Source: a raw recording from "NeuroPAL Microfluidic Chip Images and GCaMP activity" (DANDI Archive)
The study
Young adult C. elegans of NeuroPAL strain OH16230 carry a colour code that lets neurons be identified in a separate still image, and express GCaMP6s in all neuronal nuclei. The authors ask how activity across identified neurons represents chemical stimuli.

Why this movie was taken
It is one of many recordings of worms given two odours and a salt, in an order that varies between animals. The worm is semi-immobilized in a microfluidic chip. Round spots are nuclei, brighter when calcium rises; fine specks behind the brain are probably autofluorescent gut granules. Pulses: 2,3-pentanedione 19.8 to 29.8 s, 2-butanone 79.8 to 89.8 s, 160 mM NaCl 139.8 to 149.8 s. One grey panel, spinning-disk confocal, maximum projection of 21 planes 1.5 µm apart, so nuclei at different depths can overlap. Four volumes a second, three averaged per frame (0.75 s); 240 frames, 0 to 179.2 s, an excerpt of the recording. Stated pixel size 0.267 µm. Fixed contrast, gamma 0.7; motion and bleaching not corrected. The colour code is not shown, so neurons cannot be named here.

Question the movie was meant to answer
Does calcium in head neurons change during or after each chemical pulse, and if so in which nuclei and when?

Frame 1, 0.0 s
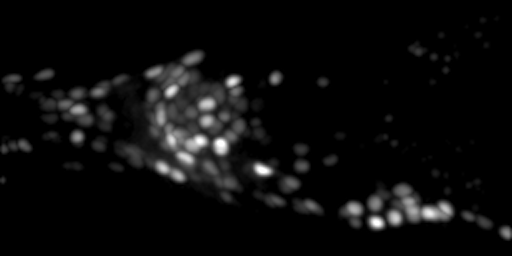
We are looking at the head nervous system of a young adult worm before any stimulus. A small group of nuclei, the anterior ganglion, lies toward the nose. The darker, nucleus-poor gap behind it is probably the nerve ring, where neurites synapse. The dense cluster behind the gap holds the lateral, dorsal and ventral ganglia around the pharynx. The tight ventral group farther back is probably the retrovesicular ganglion, leading into the ventral nerve cord.

In other work, amphid sensory neurons detect chemicals at ciliated endings in the nose and signal to interneurons in the ring, which drive motor neurons. AWC neurons respond to butanone and pentanedione, typically losing calcium when odour arrives and gaining it on removal; the ASE pair splits salt increases and decreases. The pulses therefore test both onset and offset responses. Nuclear GCaMP6s follows these calcium changes with some delay.

The network is now at its pre-pulse baseline, about 20 s before pentanedione. A few nuclei in the ventral part of the main cluster and in the retrovesicular group are far brighter than their neighbours, but this could reflect tonic calcium, reporter level or overlapping nuclei. One frame cannot separate these; only each nucleus's change over time can reveal activity.

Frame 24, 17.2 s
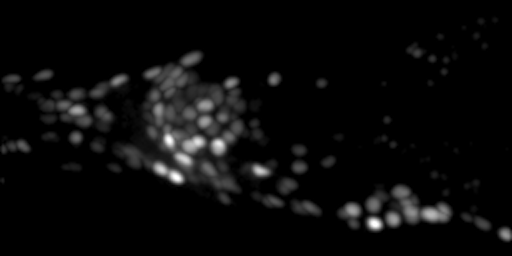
The brain is already active without odour: pentanedione does not arrive until 19.8 s, yet individual neurons move in opposite directions. A dorsal neuron just behind the nerve ring loses nuclear calcium slowly, then drops abruptly between 13.5 and 18 s. A dorsal neuron at the rear of the main cluster and the bright isolated ventral neuron behind it decline more evenly. A lateral neuron at the ring-facing edge and two retrovesicular neurons fade together over the first 10 s or so, as if an earlier shared event were ending. Meanwhile the rear member of the ventral pair near the ring brightens to a plateau by about 12 s, a ventral neuron beside the ring rises, and a dorsal neuron just ahead of the ring climbs from about 6 s onward. One ventral cord neuron flares to a peak near 4.5 s, then falls back.

Bleaching is a poor explanation, because several dimmer nuclei hold a constant signal. In other work, immobilized worms alternate between forward and reverse motor-command states [PMC6624016]; the tail of one such state is plausible here. The coming pulse must therefore be judged against a drifting baseline.

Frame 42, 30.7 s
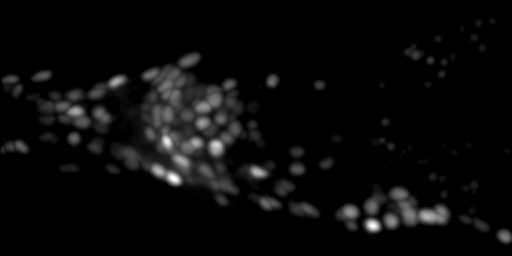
The brain's activity changes at pentanedione onset, in both directions. About 1 s after the odour arrives, between 20.2 and 23 s, a ventral neuron in the main cluster (the front member of a touching pair) loses about half its nuclear calcium and stays low. Two fainter neurons at the ring-facing edge are suppressed over the same seconds, also by about half. A neuron just behind that edge brightens by 21.0 s, although it had risen once on its own before the odour. From about 23 s two more rise from near background: one just dorsal to it and a large dorsal-rear nucleus. These gains hold until about 28.5 s and are weakening by 30.7 s, just after the odour ends.

The timing and shared decay suggest an odour response rather than the earlier drift, though one trial cannot exclude coincidence. The falling neurons fit odour-suppressed cells such as AWC, or interneurons downstream; the rising ones could be odour-activated sensory neurons or disinhibited partners, the later ones perhaps reached through the network. A small nucleus near the nose starts to brighten at 28.5 to 29.2 s, slightly before the pulse ends, which argues against a clean offset response. The ventral neuron has regained almost nothing by 30.7 s.

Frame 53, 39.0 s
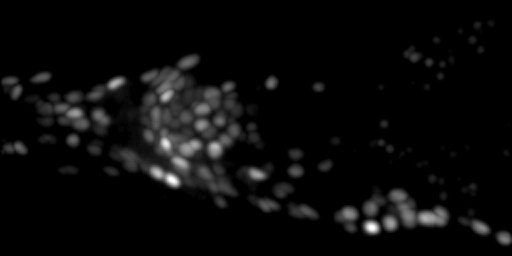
Pentanedione removal is followed by the end of the odour-on pattern. The neurons that gained calcium during the pulse lose it: those near the ring-facing edge have largely faded by 33.7 s, while the dorsal-rear one falls a little more slowly. The suppressed neurons begin to refill within about 1 s of removal, from 30.7 s, the ring-edge ones together with the ventral neuron of the touching pair. The ventral neuron nearly matches its partner by 39.0 s but is still below its own level before the odour. The prompt start fits release from odour suppression, but the slow climb lacks the sharp overshoot expected of a strong AWC-type OFF response.

A dorsal neuron behind the ring starts rising at about 30 s, is clearly bright by 34.5 s and stays high. The small nose-side nucleus climbs until about 35 s; since it began before removal, it is not clearly an offset response. A ventral cord neuron brightens abruptly at 35 to 37 s and is still high at 39.0 s. This delay could reflect sensory offset reaching motor circuits, but the cord and dorsal neurons were also active before odour, so a spontaneous motor-state change remains plausible.

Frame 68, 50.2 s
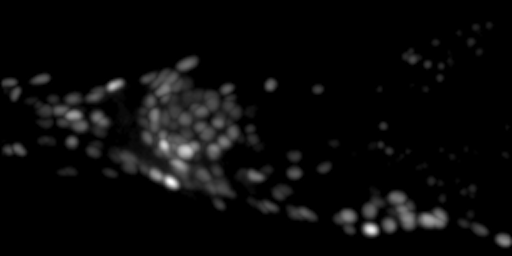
The brain is leaving its post-odour state, as short-lived gains fade and the odour-suppressed neuron keeps recovering. The dorsal neuron behind the ring holds its calcium until about 43 s, then falls to near its neighbours' level by 46.5 to 48 s, so its post-odour rise was a transient of roughly 12 to 15 s. The raised ventral cord neuron declines from about 39 s, pauses, and falls again after 46 s. Their overlapping falls are compatible with a shared circuit state ending, but do not show that one drives the other.

The suppressed ventral neuron instead gains calcium steadily, passes its pre-odour level at about 45 s and now clearly outshines its touching partner. A recovery lasting some 15 to 20 s looks more like slow refilling or network drift than a fast sensory OFF spike, though nuclear GCaMP blurs timing. Meanwhile a large ventral-rear neuron, two mid-cluster neurons and the isolated ventral neuron dim together, faster from about 48 s. Other nuclei hold a constant signal, so bleaching does not explain this; a whole group of neurons that had been active since the start is losing its drive, probably network drift this long after odour removal.

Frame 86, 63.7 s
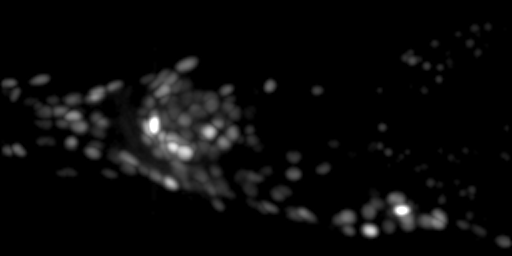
The head network switches state without a chemical cue: pentanedione ended almost 30 s earlier and butanone is 16 s away. First a large group goes quiet together. Between about 49 and 54 s, the ventral neuron beside the ring, the front member of the ventral pair, the isolated ventral neuron, the large ventral-rear neuron, mid-cluster neurons and a retrovesicular neuron all lose the calcium they had carried since the start; the dorsal neuron just ahead of the ring follows by 57–59 s. A second group then switches on. A ventral-cluster neuron, in contact with the front of the odour-suppressed one, climbs gradually from 51 s. A lateral neuron at the ring-facing edge, a mid-cluster neuron and a retrovesicular neuron turn up around 56 s and climb steeply through 61.5 s.

The exchange between two groups spread over separate ganglia suggests shared synaptic or gap-junction drive. In other work, immobilized worms alternate between a forward state and a fictive reversal in which command interneurons such as AVA, AVE, RIM and AIB rise together [PMC6624016]. That is the likeliest reading here, but identity and direction remain guesses. A delayed odour effect is possible but less likely. Butanone may therefore arrive on a different network state from pentanedione.

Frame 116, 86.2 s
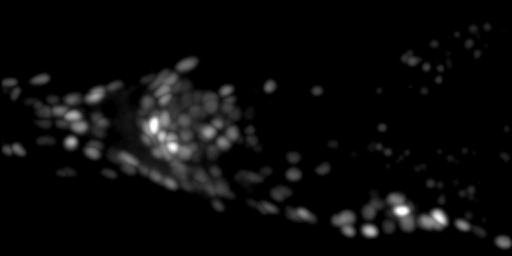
Butanone reaches a brain whose motor circuit is already changing. Before the 79.8 s pulse, a neuron at the front of the retrovesicular group rises sharply, peaks near 71 s and largely subsides by 82.5 s. A rear retrovesicular neuron climbs from about 71 s, and the cord neuron behind it flares at 78 to 80 s and again near 85 s. Meanwhile the rear member of the ventral pair near the ring and the raised mid-cluster neuron fade. Staggered timing suggests motor-circuit turnover after the earlier state switch rather than odour drive.

After onset, the neuron that pentanedione suppressed is suppressed again. It now sits as the rear partner of the ventral-cluster neuron that joined at the state switch; steady until 79.5 s, it dims by 82.5 s and has lost half its calcium by 86.2 s. The neuron just behind the ring-facing edge that rose in pentanedione also rises again, by 81 s. The two later pentanedione responders stay flat. One OFF-type and one ON-type response shared by two odours fit either broadly tuned sensory cells or an interneuron common to several of them, although left and right neurons can lie over each other in this view. A ventral nose-side neuron also brightens, but it had been climbing for nearly 20 s before butanone, so a link to odour is weak.

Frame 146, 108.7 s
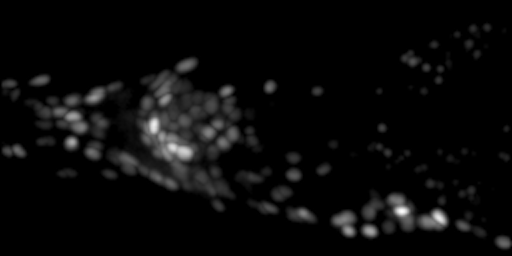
Butanone removal at 89.8 s is followed by a strong OFF response. The suppressed ventral neuron is still low at 90.0 s, begins to rise by 90.7 s, surges by 93.7 s and peaks near 96 s, about a fifth above its level before the odour. By 108.7 s it has lost about a quarter of that peak. Suppression followed by fast overshoot is the AWC-type signature that was missing after pentanedione. In other work, AWC-ON senses butanone and its partner AWC-OFF pentanedione [PMC6692327], yet here both odours suppress what appears to be one and the same nucleus. It could be two AWC nuclei lying over each other, one broadly tuned sensory cell, or an interneuron downstream; identity is still a guess. Meanwhile the odour-raised neuron just behind the ring-facing edge loses its calcium by 93.7 s, which supports an ON response.

A second, later event involves the motor system. The cord neuron dips, rises again by 97.5 s and peaks near 101 s, and a front retrovesicular neuron flares at 100 to 104 s; both then subside. A dorsal neuron behind the ring does the opposite, dimming from 98 to 106 s and recovering by 108.7 s. This opposition suggests a brief motor-state switch, possibly prompted by odour loss, though similar flares occurred spontaneously.

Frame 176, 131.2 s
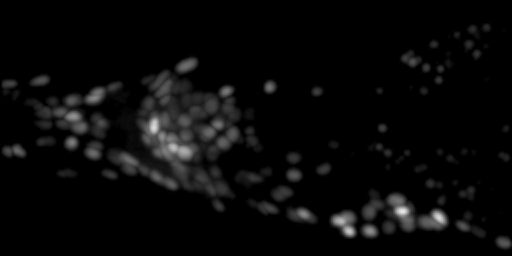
The motor-related network switches state again, with no chemical change: butanone ended about 20 s before this interval, and salt is still 8.6 s away. The dorsal neuron behind the ring regains calcium to a peak near 117 s, drops sharply by 120.0 s and is level with its neighbours from 123.7 s. At that peak the lateral neuron at the ring-facing edge and its retrovesicular partner sag together, then recover as the dorsal neuron falls. A rear retrovesicular neuron jumps at about 120 s, and a ventral neuron at the front of that group begins to rise. An adjacent neuron follows by 122 to 124 s, and both are still raised at 131.2 s.

This repeats the opposition seen near 101 s, but lasts longer and involves more cells, making two antagonistic motor programs more plausible. Which one is forward or reverse remains a guess. It also weakens the idea that odour loss prompted the earlier switch.

The butanone OFF neuron meanwhile dims slowly, consistent with an AWC-type OFF response decaying over tens of seconds; other nuclei hold steady, so bleaching is a minor part. Salt will probably meet this altered motor state, so retrovesicular signals already high cannot be credited to it.

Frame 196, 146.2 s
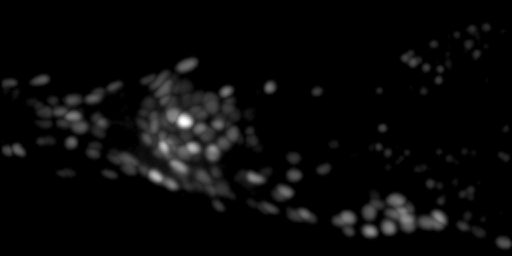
Salt arrives just as the motor network is switching again. From about 137 s, before the 139.8 s pulse, the dorsal neuron behind the ring rises, while the lateral neuron at the ring-facing edge and its retrovesicular partners lose calcium; the dorsal neuron peaks near 141 s and fades by 145 s. The group that fell silent near 50 s then returns: from about 139 s, and clearly by 144.0 s, the ventral neuron beside the ring, the ventral pair, the isolated ventral neuron, the large ventral-rear neuron and others regain calcium together. This recruitment is therefore mostly the return of an earlier network state. Salt may have hastened it, but the switch began first.

Two adjacent mid-cluster neurons behave differently. They take no part in those states and rise only from 142 to 143 s, one becoming the brightest in the field by 146.2 s; this is the best candidate for a salt-ON response, perhaps ASEL or a cell just downstream. The butanone OFF neuron, steady until 140.2 s, loses over 40% of its calcium by 146.2 s, a suppression it also showed to both odours. In other work, ASEL glutamate inhibits AIB when salt rises [PMC6333676], and AWC can itself respond to salt [PMC4577979]; either is possible. Its front partner falls along with the lateral ring-edge group, so its loss fits the state change better than salt inhibition.

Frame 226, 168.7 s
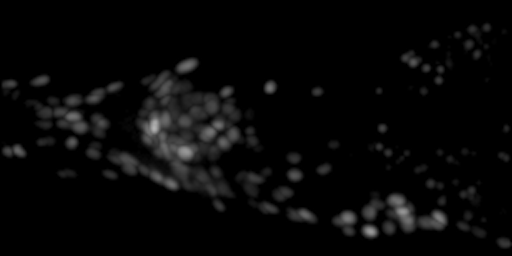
Salt removal at 149.8 s ends the salt-locked response. The brightest mid-cluster neuron holds its calcium at 150.0 s, drops steeply by 153.7 s and is near its neighbours by 157.5 s; its fainter companion falls slightly faster. Such tight tracking of the pulse supports salt-ON drive, compatible with an ASEL-type or directly downstream cell. As they fall, the butanone OFF neuron begins to refill from 150.7 s and is back near its pre-salt level by 157.5 s, without overshoot. One nucleus in this position has thus been suppressed by all three chemicals and released by each removal, which is broader than either AWC cell's textbook odour preference and makes a shared downstream interneuron at least as likely. A faint ring-edge neuron suppressed by pentanedione also brightens at salt removal.

The returned motor-related group does not follow the pulse. After a partial dip near 153 s, the ventral neuron beside the ring, the ventral pair's front member, the isolated ventral neuron and the rear-ventral neurons hold until about 160 s, then collapse together by 165 s. From 166 s the lateral neuron at the ring-facing edge switches on, and its retrovesicular partner follows, climbing more slowly. This repeats the order seen near 50 to 57 s: one group off, then the other on. A motor state is probably re-engaging; salt offset may have favoured it, but the same switch occurred without stimulus.

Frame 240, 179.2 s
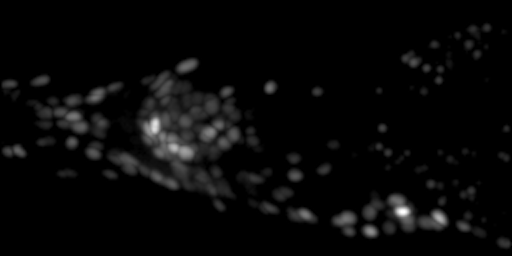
The motor-related state that began near 166 s now strengthens and spreads, about 20 to 29 s after salt ended. The lateral neuron at the ring-facing edge climbs to a plateau by about 172.5 s and holds it. The paired retrovesicular neuron lags, rising steadily all the while and outshining the rest of its ganglion by 175.5 s. A rear retrovesicular neuron gains more modestly, and a cord neuron behind it is slightly brighter by 179.2 s. The same kind of joint recruitment occurred near 57 s, so a shared motor command remains likeliest, perhaps the fictive-reversal side; identity and direction are unproven.

In the ventral cluster, the neuron touching the front of the butanone OFF neuron rises from about 172 s and climbs through 179.2 s. This is the neuron that joined the network after 51 s and fell with the lateral neuron around the salt pulse, so it is following the motor state again, with a lag, rather than recovering from salt. The OFF neuron beside it barely changes, which separates stimulus-locked activity from state-locked activity in two touching cells. With one pulse per chemical, salt's influence on this late state stays unresolved.

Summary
Amphid sensory neurons detect chemicals at the nose and signal through nerve-ring interneurons to motor circuits; nuclear GCaMP6s reports the calcium in each neuron. In this worm, a few stimulus-timed responses ride on a network that alternates between two opposed groups of neurons. The first group (ventral neurons by the ring, the isolated ventral neuron, a large ventral-rear neuron, mid-cluster and retrovesicular cells) is active from the start and falls silent together at 49–54 s. The second (a lateral neuron at the ring-facing edge, a retrovesicular neuron, a mid-cluster and a ventral-cluster neuron) switches on from 51–57 s without a cue. It gives way to the first from about 137 s, just before salt, and returns from 166 s. On top of this, one ventral-cluster nucleus loses about half its calcium in every pulse: slowly recovering after pentanedione, overshooting near 96 s after butanone, and returning to its earlier level after salt. A neuron just behind the ring-facing edge rises in both odours. Two mid-cluster neurons rise only in salt, one becoming the brightest at 146.2 s and falling steeply by 153.7 s.

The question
Partly answered. Calcium changed during and after every pulse, but each chemical came only once, over spontaneous switching. The clearest cases are the ventral nucleus suppressed at 21–30, 82–90 and 141–150 s, with recovery starting within about 1 s of each removal, and the two salt-raised mid-cluster neurons (from 142–143 s). Pentanedione also raised two neurons that butanone did not (23–30 s) and suppressed two faint ring-edge neurons. Most of the other neurons that brightened around salt had been active together before 50 s, and the switch that brought them back began before the pulse, so they cannot be credited to salt. In one other worm given the same sequence, salt moved only a few nuclei. Retrovesicular, cord and dorsal changes often began without a stimulus. Overlap and the missing colour code leave all identities, including AWC and ASEL, unproven.

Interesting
1. The lateral ring-edge neuron and a retrovesicular neuron follow each other through the whole movie (correlation 0.99): both fade over the first 10–15 s, rise at 56–62 s, sag near 117 s, fall from 137 s and rise again from 166 s. They probably share a motor command. Confidence is high for the coupling, low for its direction and cause. Test: identify both cells by NeuroPAL in unstimulated worms, then silence one.

2. The first group is not lost or bleached. Reference nuclei change by under 5% from start to end, and the isolated ventral neuron and the ventral pair come back at 141–160 s, though to between a third and three quarters of their early brightness, before falling silent again. Two mutually exclusive network states, with the first perhaps weakening through adaptation, would explain this. Confidence is moderate. Test: record longer without stimuli and ask whether each return is weaker, at several light doses.

3. One nucleus is suppressed by two odours and a salt. AWC-ON is known for butanone and AWC-OFF for pentanedione [PMC6692327], so this could be two overlapping AWC nuclei, or an interneuron where the pathways meet; AIB, for example, is inhibited by ASEL when salt rises [PMC6333676]. Confidence is high in the three drops, low in the mechanism. Test: read the colour code and separate depths, then give repeated salt and osmolarity-matched sorbitol pulses to wild-type and *unc-13* or *unc-31* worms, and to worms with ASE silenced.

